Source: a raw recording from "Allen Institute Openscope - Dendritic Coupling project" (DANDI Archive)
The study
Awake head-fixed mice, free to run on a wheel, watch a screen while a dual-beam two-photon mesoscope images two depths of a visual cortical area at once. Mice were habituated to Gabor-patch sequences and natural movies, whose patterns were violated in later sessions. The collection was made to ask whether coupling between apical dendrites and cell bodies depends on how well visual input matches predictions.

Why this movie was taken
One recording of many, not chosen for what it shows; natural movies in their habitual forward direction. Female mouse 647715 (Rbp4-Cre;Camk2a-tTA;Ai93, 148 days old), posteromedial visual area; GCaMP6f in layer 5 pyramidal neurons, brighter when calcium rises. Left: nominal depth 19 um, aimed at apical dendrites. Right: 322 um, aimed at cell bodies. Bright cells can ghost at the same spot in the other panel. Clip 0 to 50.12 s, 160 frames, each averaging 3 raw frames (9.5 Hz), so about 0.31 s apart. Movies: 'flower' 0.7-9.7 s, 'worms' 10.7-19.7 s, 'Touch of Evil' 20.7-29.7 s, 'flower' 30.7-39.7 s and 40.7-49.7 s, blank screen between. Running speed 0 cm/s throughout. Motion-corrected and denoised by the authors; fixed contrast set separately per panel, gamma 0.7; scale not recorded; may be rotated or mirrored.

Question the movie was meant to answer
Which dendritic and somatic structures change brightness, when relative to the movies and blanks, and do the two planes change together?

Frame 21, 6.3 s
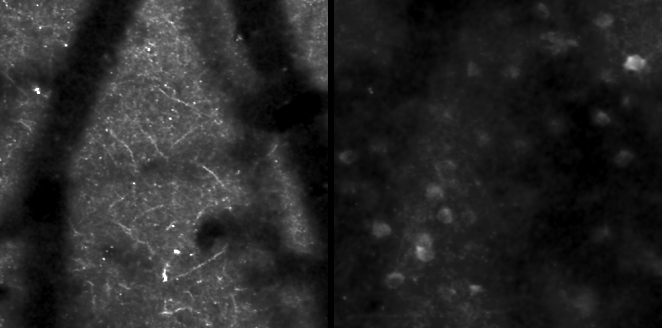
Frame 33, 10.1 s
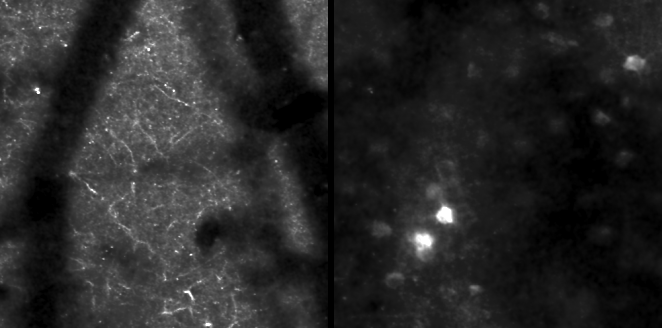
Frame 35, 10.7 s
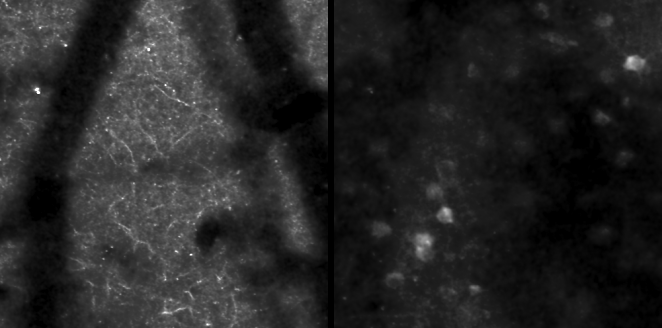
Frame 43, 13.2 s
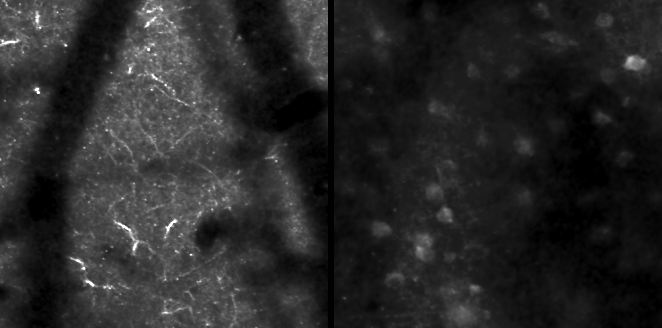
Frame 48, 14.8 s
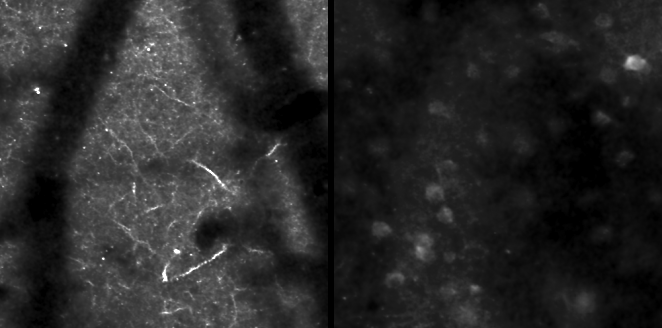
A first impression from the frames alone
One edge neuron responds at nearly the same phase of all three 'flower' showings, strongest in the last, with layer 1 activity then. Frames and notes: the soma rises about 4.3, 4.3 and 4.7-5.0 s into the three showings, with no clear burst in the other movies. The response is weak in the second and brightest in the third (45.4-45.7 s), when thin layer 1 processes also rise. The notes report a peak at the same phase three days later in what appears to be the same cell. Inference: a scene-selective, stable cell whose tuft may be engaged only when somatic firing is strong. A varying detection threshold would give the same impression, and the layer 1 link is untraced.

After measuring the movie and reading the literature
One neuron fires at one flower-movie moment
One neuron in a mouse's higher visual cortex brightened about 4.3 to 5 seconds into each of three flower-clip showings and, in what looks like the same cell three days later, in a fourth, but the surface dendrites that lit up with its biggest response could not be shown to belong to it.

Not testable here: what was on the screen at that moment, gaze and pupil, the remaining flower repeats, and any path from soma to layer 1. What follows is timing only.

The cell is real. A dim layer 5 soma near the edge of the deep panel brightens 4.3, 4.3 and 4.7-5.0 s into the three flower showings, by 98, 40 and 131 raw units over a noise of about 0.7, and stays at baseline through 'worms' and 'Touch of Evil'. Events share one soma-shaped footprint, the deep plane moved by at most 0.1 px, and pixels are unsaturated. Three-frame averaging and denoising can blur an onset but cannot place events many seconds apart at one movie phase. In the first showing the cell also fired at 1.2 s, more than in its whole second showing; that burst never repeats. The amplitudes form no series.

Chance must be taken seriously. The peak spread is unlikely for this cell alone (p = 0.003), but a circular shift of the whole trace is not significant. It is the only one of 33 cells that responded in all three showings. Three days later the registered soma has its largest event 4.9 s into the one flower showing, and its trace there correlates 0.93 with the earlier average, best of 11 comparable cells, 5 of which kept their phase. This is weaker than it sounds: 4 of 55 cells in that clip peak at the same moment. A dim object sits at the registered place in the Gabor clip and shows no comparable event. I put a time-locked movie response at about 80%.

The layer 1 link is not supported. Nine thin processes light up with the largest response (frames 145-146). Outside it they are unrelated to the soma (-0.17 to 0.26), several fire at about 17 or 37 s while the soma is silent, and they do not follow the first response. Soma-seeded layer 1 correlations do not exceed shifted controls, although the same test finds a bright neuron and a layer 1 seed. Two small layer 1 sites do rise with the soma on both days; they are leads, not evidence. A tuft outside the plane cannot be excluded.

No paper on this dataset was found. The nearest, PMC8397750, reports movie episodes with stable timing and unstable gain over weeks in V1; PMC10619982 reports movie fields in nearly all AM-PM units; PMC6974354 reports amplitude-dependent loss of somatic events towards the tuft. One layer 5 PM example with four showings is what remains, so it scores low.

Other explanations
1. Chance alignment of spontaneous bursts. For: few trials, one cell of 33, whole-trace shift not significant, 4 of 55 cells match on day 151. Against: silence in both other movies, r = 0.93 across days. About 10%.

2. Edge, motion, denoising or averaging artefact. The display averages 3 raw frames and the authors denoised the data; both can smear events over neighbouring frames and blur onset by about 0.3 s, but cannot place events 10 or more seconds apart at one phase of a movie. Shifts at most 0.1 px, soma-shaped footprints. Under 3%. Against my reading: at frame 112 a soma below it (15,188) and one at (290,155) rise too, so showing 2 coincided with a small multi-cell event.

3. Arousal, pupil or gaze locked to the clip. Running was 0; pupil and gaze not available. Cannot be excluded; 10-15% as a contributor, overlapping with the best explanation.

4. Layer 1 processes are this cell's tuft, recruited only by strong firing. For: one coincident event in the same frames; registered ROI near (182,115) peaks with the soma on day 151 (z 19.5 and 14.0 at frames 145-146), and a small patch near (115,135) there rises in both clips (main r = 0.74, z 34.7). These two sites are the only leads for a link. Against: most ROIs lie 170-310 px from the soma in xy (scale unrecorded); several fire strongly at 17.0-17.7 s and 36.9-37.2 s with the soma silent; nothing comparable with the 98-unit response; soma-seeded pixel correlations are within the shift null (193 px above 0.6 against a 95th percentile of 380). The same test does find two visible cases: the bright cell (305,65) gives 914 px against 73, and a layer 1 seed 662 against 403. About 5%.

5. Layer 1 processes belong to other neurons active then, possibly driven by the same clip moment. Frames 145-146 rank only 20th and 30th of 160 for layer 1 activity. About 90%.

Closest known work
NEAREST: PMC8397750 (opened; Xia et al. 2021). Same: single neurons in awake mice respond to a repeated natural movie in brief episodes that keep their timing across weeks while their gain varies. Differs: V1 layer 2/3, GCaMP6s, 30 trials per session, no dendrites. Left as new: one layer 5 PM example with four showings, a new case of no general consequence.

PMC10619982 (opened; Purandare and Mehta 2023). Same: 97% of AM-PM units are movie-tuned, mean 6.3 movie fields per cell, tuning intact in immobile mice. Differs: Neuropixels, no dendrites.

PMC8397766 (opened; Marks and Goard 2021). Same: longitudinal natural-movie imaging of the same cells. Differs: V1; reports drift over weeks.

PMC6974354 (opened; Francioni et al. 2019). Same kind as the tuft reading: about 40% of somatic events attenuate towards the tuft depending on amplitude and distance. Differs: V1, anatomically reconstructed neurons.

PMC10335829 (opened): background only. PMC7018721 (not opened; abstract only): sparse, reliable natural-image coding.

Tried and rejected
- Whole-field layer 1 activity against soma: r = -0.04.
- Pixelwise layer 1 correlation with circular-shift null: no excess for the edge soma, while the same test detects two visible cases.
- Layer 1 within 100 px of the soma in the main clip: 3, 18, 29, 16 bright px at frames 144-147 against a 95th percentile of 138.
- A layer 1 group near the soma position in 15984538, around (31,139), lights at frames 143-146, starting about 0.6 s before the soma's main rise; the same positions in the main clip are silent at all soma events, so it was not accepted as the tuft. A depth difference (nominal 19 against 12 um) could explain the mismatch.
- A movie-wide salient moment: in the main clip the active-cell count does not peak consistently at 3.6-5.4 s of flower; in 15984538 it does (9 of 55 per bin).
- Generality: another mouse shows 7 coincident-peak cells of 13 responding in both flower showings (null mean 1.8), but the 'worms' showings there (4, null 2.9) and 'Touch of Evil' in 15984538 (0 of 5) show no excess. No wider claim is made.
- Crosstalk: the layer 1 ROIs do not lie at the soma position.

